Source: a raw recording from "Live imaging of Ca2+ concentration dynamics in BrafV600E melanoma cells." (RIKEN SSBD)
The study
The authors ask what triggers Ca2+ transients in mouse tumour cells, used as a proxy for prostaglandin E2 secretion, by intravital imaging, cultured-cell recordings and whole-mouse bioluminescence.

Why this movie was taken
It is one of a set of 3-minute recordings of parental or Tbxa2r-knockout cells, taken in sequence in six dishes as medium and then thromboxane receptor agonists were added. Here, serum-starved BrafV600E mouse melanoma cells lacking the thromboxane A2 receptor express GCaMP6s (brighter when cytosolic Ca2+ rises). Wide-field, 40x. Treatment: 500 nM I-BOP, a receptor agonist; addition time not recorded, inferred around the start. Inferred earlier steps: medium (11 min before), 10 nM (7 min) and 100 nM I-BOP (4 min); no washout recorded. Left: GCaMP6s in grey, fixed contrast, gamma 0.7. Right: dF/F of the same field, black (0) through red and yellow to white (1 or more); F is each pixel's 20th percentile, background included, with field-wide changes subtracted. Movement and focus shifts also appear in dF/F; a rise lasting the whole movie does not. 19 frames, about 10 s apart (4 s exposure), 0-180 s, so brief events can be missed; 0.568 µm per pixel; binned 5 x 5, hot pixels rejected, lightly smoothed.

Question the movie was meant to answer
Does Ca2+ change in receptor-knockout cells during the 500 nM I-BOP recording, and if so, when and in which cells?

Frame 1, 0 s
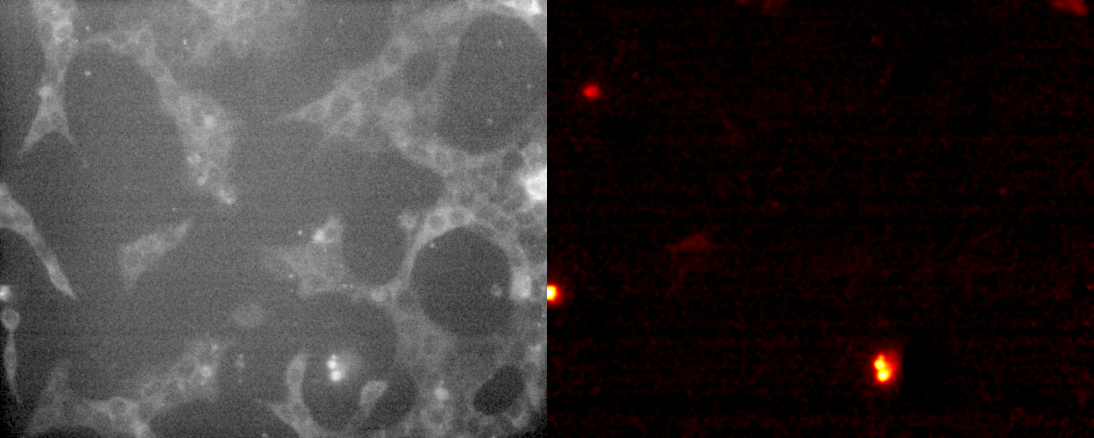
These BrafV600E melanoma cells grow as a branching network of joined, spindle-shaped cells around cell-free gaps, with a few cells lying alone. In cells that carry it, the thromboxane A2 receptor typically couples through Gq to phospholipase C (PMC2680975); the IP3 produced releases Ca2+ from the endoplasmic reticulum, and Ca2+ can activate cytosolic phospholipase A2, which frees arachidonic acid for prostaglandin E2 synthesis (PMC10945702). That is why the authors use Ca2+ as a proxy for secretion. These cells lack the receptor, so 500 nM I-BOP tests whether the agonist can raise Ca2+ by any other route. The inferred 10 and 100 nM steps mean they are probably not naive to the drug.

At the start the network is quiet: GCaMP6s shows the cell bodies at modest brightness, many with darker round centres that are probably nuclei, and dF/F is near zero across nearly all of them. One isolated spindle cell in the open area is slightly raised, as are cells at the upper edge, which could be the tail of a small Ca2+ rise or a slight shift in shape or focus. The strongest signals come from compact round bodies, including a bright pair attached to a dimmer rounded body in a cell-free gap. They are probably loose dying cells or debris rather than responding melanoma cells.

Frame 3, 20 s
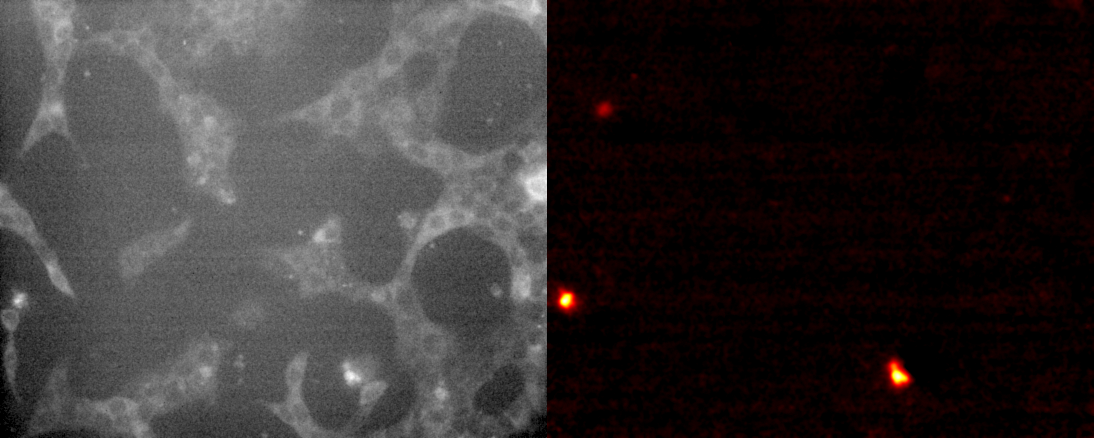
Nearly all the attached knockout cells stay at resting Ca2+ through the first 20 s, and no clear new rise starts. If I-BOP was already present, it has not opened an alternative route to Ca2+ release that this sampling can catch. The isolated spindle cell falls back close to baseline by 10 s with its outline unchanged, while the cells at the upper corner decline more slowly and are still slightly raised at 20 s. That fits Ca2+ being pumped back into the ER or out of the cell after small rises that began before recording. With no onset seen, these decays cannot be tied to the drug, and a focus shift remains possible, mainly for the corner cells, which are cut by the edge of the field.

The compact bodies now look clearly like loose material: the bright pair, the one at the left edge and a fainter one passing over the upper-left spindle cell all drift the same way, by roughly 10 µm in 20 s. That is far faster than melanoma cells crawl, so medium flow, perhaps from the addition, is probably carrying them.

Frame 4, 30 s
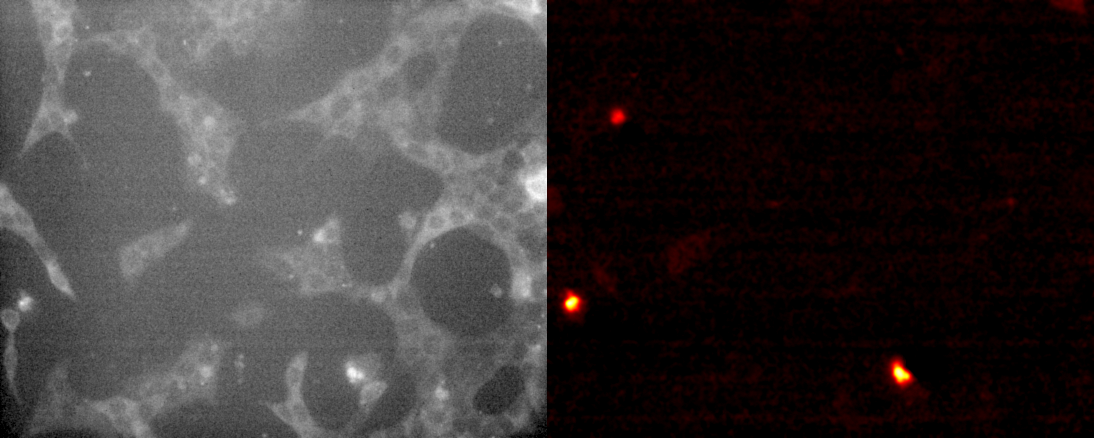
A few knockout cells now show a faint rise, while most of the network stays at resting Ca2+. The isolated spindle cell brightens over its whole body, by about 30% above the surrounding background since 20 s, with no change in outline or position. A spindle cell at the left edge, whose tip was already faintly brighter at 20 s, also rises, and the fading cells at the upper right corner tick up slightly. A rise filling the cell body fits a small cytosolic Ca2+ increase, perhaps brief ER release or Ca2+ entry. The field as a whole is a little brighter here, which could lift the corner signal, but most attached cells keep their brightness relative to their surroundings, so illumination or focus alone explains the isolated cell poorly. Because that cell was also raised at 0 s, recurring weak activity in the same cell is more likely. The rises are too faint and patchy to count as a response to I-BOP unless they grow or persist.

The loose bodies still give the strongest signals but now drift unequally: the one over the upper-left spindle cell moves about 8 µm, the bright pair barely 2 µm. Uneven medium flow or weak attachment could explain this.

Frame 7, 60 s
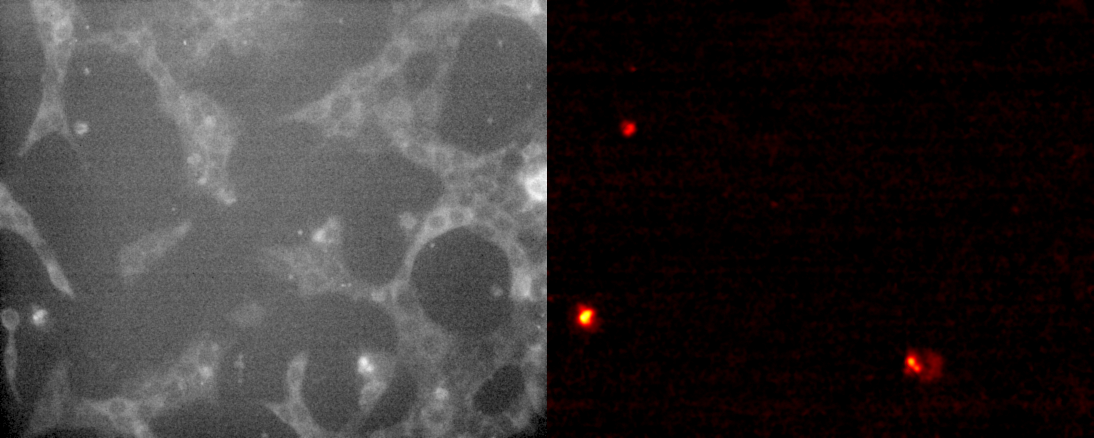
The few weak Ca2+ rises die away, leaving nearly all attached knockout cells at rest at one minute. They do not end together: the isolated spindle cell is back near baseline by 40 s, the left-edge spindle cell stays faintly raised until about 50 s, and the upper corner continues its slow decline. A single focus or illumination jump should end in all of them at once, so small separate Ca2+ rises are more likely, at least in the isolated and left-edge cells, with pumps clearing each at its own pace. By the test set at 30 s, they are not an I-BOP response. If the agonist is present, this fits a requirement for the missing receptor, though only parental cells could show that the drug was active.

The new glow beside the bright pair at 50-60 s is not a Ca2+ rise. The dim rounded body, roughly 17 µm across and probably a detached cell, has carried the pair since the start and has now moved onto new ground. It drifts sideways and up the gap while the other two loose bodies drift obliquely downward, so one uniform flow no longer explains them; local eddies or a tether could.

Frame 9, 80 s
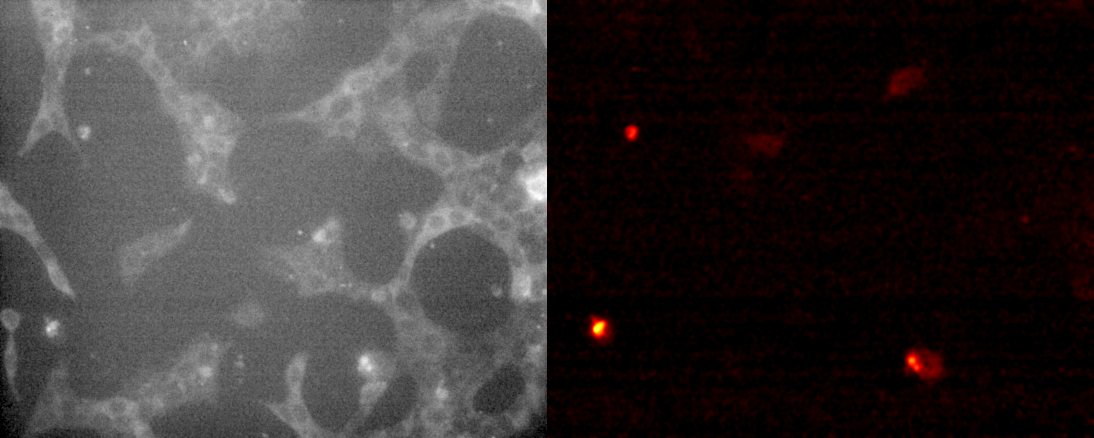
A few individual knockout cells now show small, separate Ca2+ rises, while the rest of the network stays at rest. The isolated spindle cell brightens across its body at 70 s and is back to baseline by 80 s. One cell at the edge of the upper-left-central cluster is raised at both 70 and 80 s, and another in the upper-right arm stands out at 80 s. Each signal fills one cell-sized area, their timings differ and neighbours do not follow. That fits cell-autonomous ER release or Ca2+ entry better than a focus shift, and gives no sign of spread between cells.

This is the isolated cell's third rise, after 0 and 30 s, and about as large as the others, so recurring activity in this cell is now well supported. Scattered, unsynchronised rises suggest spontaneous activity rather than a shared I-BOP response, though a weak off-target effect cannot be excluded. The brightest signals are still the loose bodies, the left-edge one drifting about 9 µm.

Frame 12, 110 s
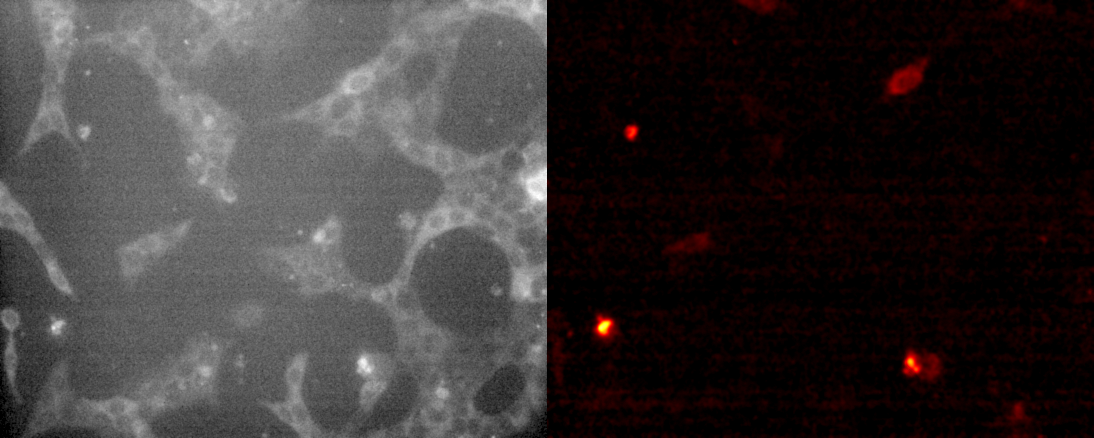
One knockout cell in the upper-right arm now sustains raised Ca2+. The signal that appeared there at 80 s strengthens by 90 s and is still up at 110 s, filling the cell while its outline stays fixed and its joined neighbours remain at rest. A rise held for at least 30 s probably needs continuing ER release or Ca2+ entry, although rapid spikes merged by the slow sampling and slow GCaMP6s decay could look the same. The left-central cell, by contrast, returns to baseline by 90 s.

The isolated spindle cell rises again at 110 s, its fourth time, at intervals of 30 to 40 s. That supports recurring cell-autonomous activity, though the sampling is too sparse to prove a rhythm. Weaker signals also persist at the top edge from 90 s and build near the lower-right corner, where a focus shift is harder to exclude.

More cells are active than in the first minute, but they remain few and unsynchronised. This looks more like spontaneous activity than a shared I-BOP response, although a slow off-target effect in some cells remains possible.

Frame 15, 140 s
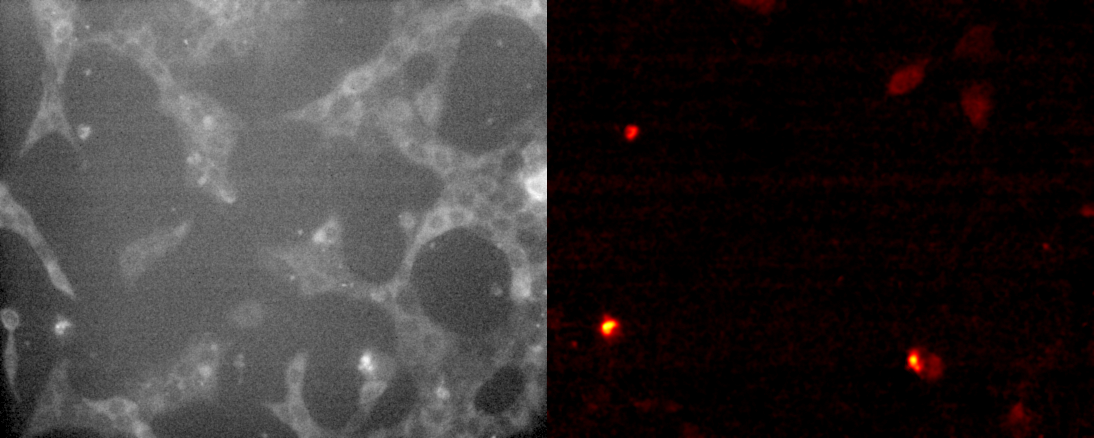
Ca2+ activity is now gathering in the upper-right arm, though most knockout cells stay at rest. The cell there that rose at 80 s is still raised after a full minute, slightly weaker than at 110 s, so Ca2+ supply probably still nearly matches clearance. Two cells about 45 µm from it, on either side of a small gap in the network, join in: the lower one starts faintly at 120 s, the upper one follows at about 130 s, and both strengthen through 140 s. This gradual, cell-filling rise argues against a focus jump.

The clustering weakens my view that the rises are independent: a shared local signal, such as released ATP or junctional coupling, is possible, but no front links the cells and coincidence would look the same.

Elsewhere, the isolated spindle cell is near baseline by 120 s. The upper-left-central cell that rose at 70-80 s peaks a second time at 120 s, about 40 s after its first peak, so repeated firing is not unique to the isolated cell; a neighbour about 25 µm away, weakly raised since 100 s, peaks alongside it, and both recover by 130 s. Such varied onsets and durations still do not resemble a shared I-BOP response, although a delayed off-target effect remains possible.

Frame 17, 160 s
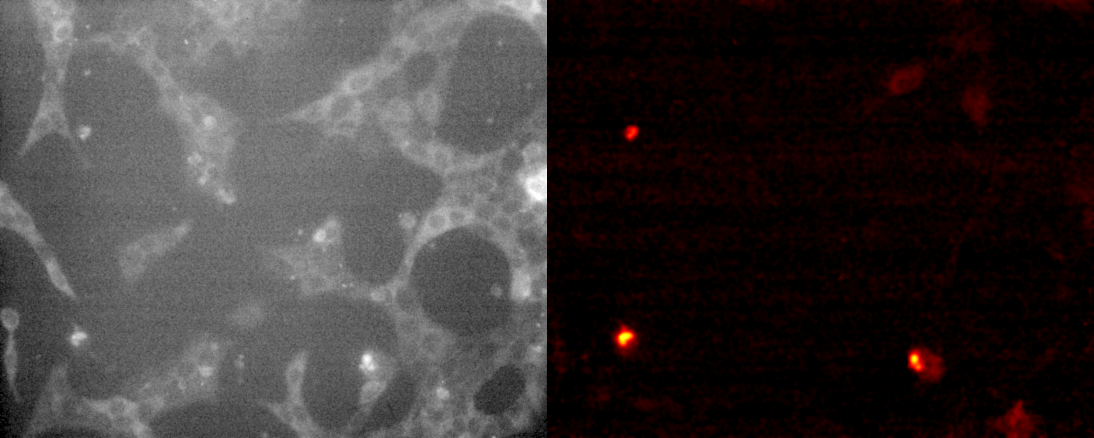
The three raised cells in the upper-right arm are now dimming. The first has declined slowly since 110 s, while the two beside the gap hold their peak through 150 s and weaken by 160 s, the upper one to about half its peak. Clearance by ER and plasma-membrane pumps has probably overtaken waning Ca2+ release or entry. The first cell's decline takes tens of seconds, slower than GCaMP6s unbinds Ca2+ (rates of about 1-5 per second at 20 °C, PMC5138832), so its supply probably tapers off rather than stopping abruptly. Loss in all three by 160 s could reflect a fading local signal, but independent decays would look similar.

Meanwhile, the patch of one or a few cells near the lower-right corner steps up at 150 s and holds at 160 s. Several small areas, including a cell in the lower-left network, brighten weakly at 150 s and largely fade by 160 s. Their coincidence in one slightly brighter frame leaves a brief illumination or focus change possible for these, but not for the patch, which stays up while the other group falls, though local movement could still contribute to it. The isolated spindle cell has stayed quiet since 120 s, so its earlier 30 to 40 s spacing has not held. With opposite trends in different places and most cells at rest, a shared I-BOP response still looks unlikely.

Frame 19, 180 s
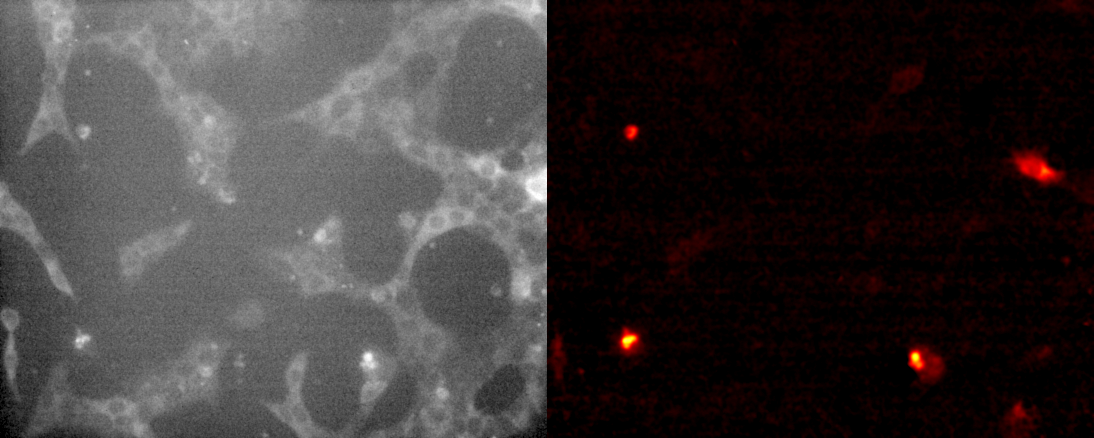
One attached knockout cell, at the junction beside the right-hand network's small gap, now produces the recording's strongest attached-cell Ca2+ rise. It starts faintly at 170 s and by 180 s fills the cytoplasm around a darker nucleus, much faster than the earlier gradual rises, suggesting regenerative ER release, perhaps through IP3 receptors. The gap's edge shifts slightly at 170 s, so contraction could contribute, but movement alone would hardly brighten the whole cell. It lies about 50 µm from the nearest of the fading upper-right cells, yet no front links them; only weak signal appears on its right side.

In the upper-right arm, the lower cell beside the gap drops to baseline between 170 and 180 s, while the first to rise stays faintly raised, 100 s after onset. The lower-right patch weakens. A slender two-ended cell at the left edge, weakly raised at 100-140 s, brightens more clearly at 170 s and is still up at 180 s, and the isolated spindle cell rises again, more weakly, from 170 s, 60 s after its last rise.

So Ca2+ does change without the receptor, but in few cells, at scattered times, mostly after 70 s. A medium-only recording labelled with the same knockout name shows equally scattered single-cell rises, which favours spontaneous or local signalling over a shared I-BOP response; a delayed off-target effect in some cells remains possible.

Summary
In melanoma cells with the thromboxane A2 receptor, an agonist typically acts through Gq and phospholipase C to release ER Ca2+, which can promote prostaglandin E2 synthesis (PMC2680975, PMC10945702). These cells lack the receptor, and most stayed at resting Ca2+ throughout. From 0 to 60 s, only faint rises appeared: in the isolated spindle cell at 0 and 30 s, in a left-edge spindle cell until about 50 s, and in upper-corner cells whose slow fading could partly be focus. The isolated cell rose again at 70 and 110 s, and more weakly at 170-180 s. A cell in the upper-left-central cluster rose at 70-80 s and again at 120 s. One cell in the upper-right arm rose at 80 s and stayed raised, though weakly by the end. Two cells about 45 µm away joined at 120-130 s, held until 150 s and then dimmed as clearance probably overtook release or entry. A lower-right patch built from 90 s, stepped up at 150 s and was still raised at 180 s. The strongest attached-cell rise came last, at 170-180 s, in one cell beside the right-hand network's small gap, while a slender left-edge cell also brightened. The brightest signals came from loose bodies moving over or between cells.

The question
Yes, Ca2+ changes, but in few cells and at scattered times, mostly after 70 s. The clearest are the upper-right arm cell (from 80 s), its two neighbours (peaking at 140-150 s) and the cell by the small gap (170-180 s). The 80, 140 and 180 s frames show these best; the 0 and 30 s frames show the quieter start. No shared rise occurs, which fits a need for the receptor. Spontaneous or local signalling is the likelier source, because a medium-only recording labelled with the same knockout name shows roughly as many scattered single-cell rises. The movie answers when and where clearly, but the cause only partly: the medium control is a different field, agonist timing is inferred, earlier doses may matter, brief events can be missed, and a rise lasting the whole movie would not show in dF/F. Proof that the drug was active is also missing: the one parental agonist recording compared, made after earlier I-BOP doses, shows scattered rises too.

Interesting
1. Ca2+ rises differ in duration: about 10 s or less for most in the isolated cell, about 100 s in the first upper-right cell. At least two cells fire repeatedly, the isolated cell five times and the upper-left-central cell twice, at 30 to 60 s spacing. Different balances of ER release, entry and clearance could explain this. I am fairly sure of the difference, not of the cause. Test with 1 s imaging, Ca2+-free medium and SERCA or IP3-receptor blockers.

2. Late activity gathers in the right-hand network, with three neighbouring cells raised at 140 s and another about 50 µm from the nearest at 180 s. Local ATP or junctional coupling could link them, but no front is seen, cells elsewhere are active too, and chance is possible; confidence is low. Test with apyrase, P2Y or gap-junction blockers, and spatial statistics against the medium recordings.

3. The loose body beside the upper-left spindle cell comes to rest by 70 s and holds its place, while the left-edge body pauses from about 90 to 130 s and then moves on. The melanoma cell may have caught a dying cell or fragment on its process, or local flow may have ceased; confidence is low. Test with membrane and death dyes and gentle flow.

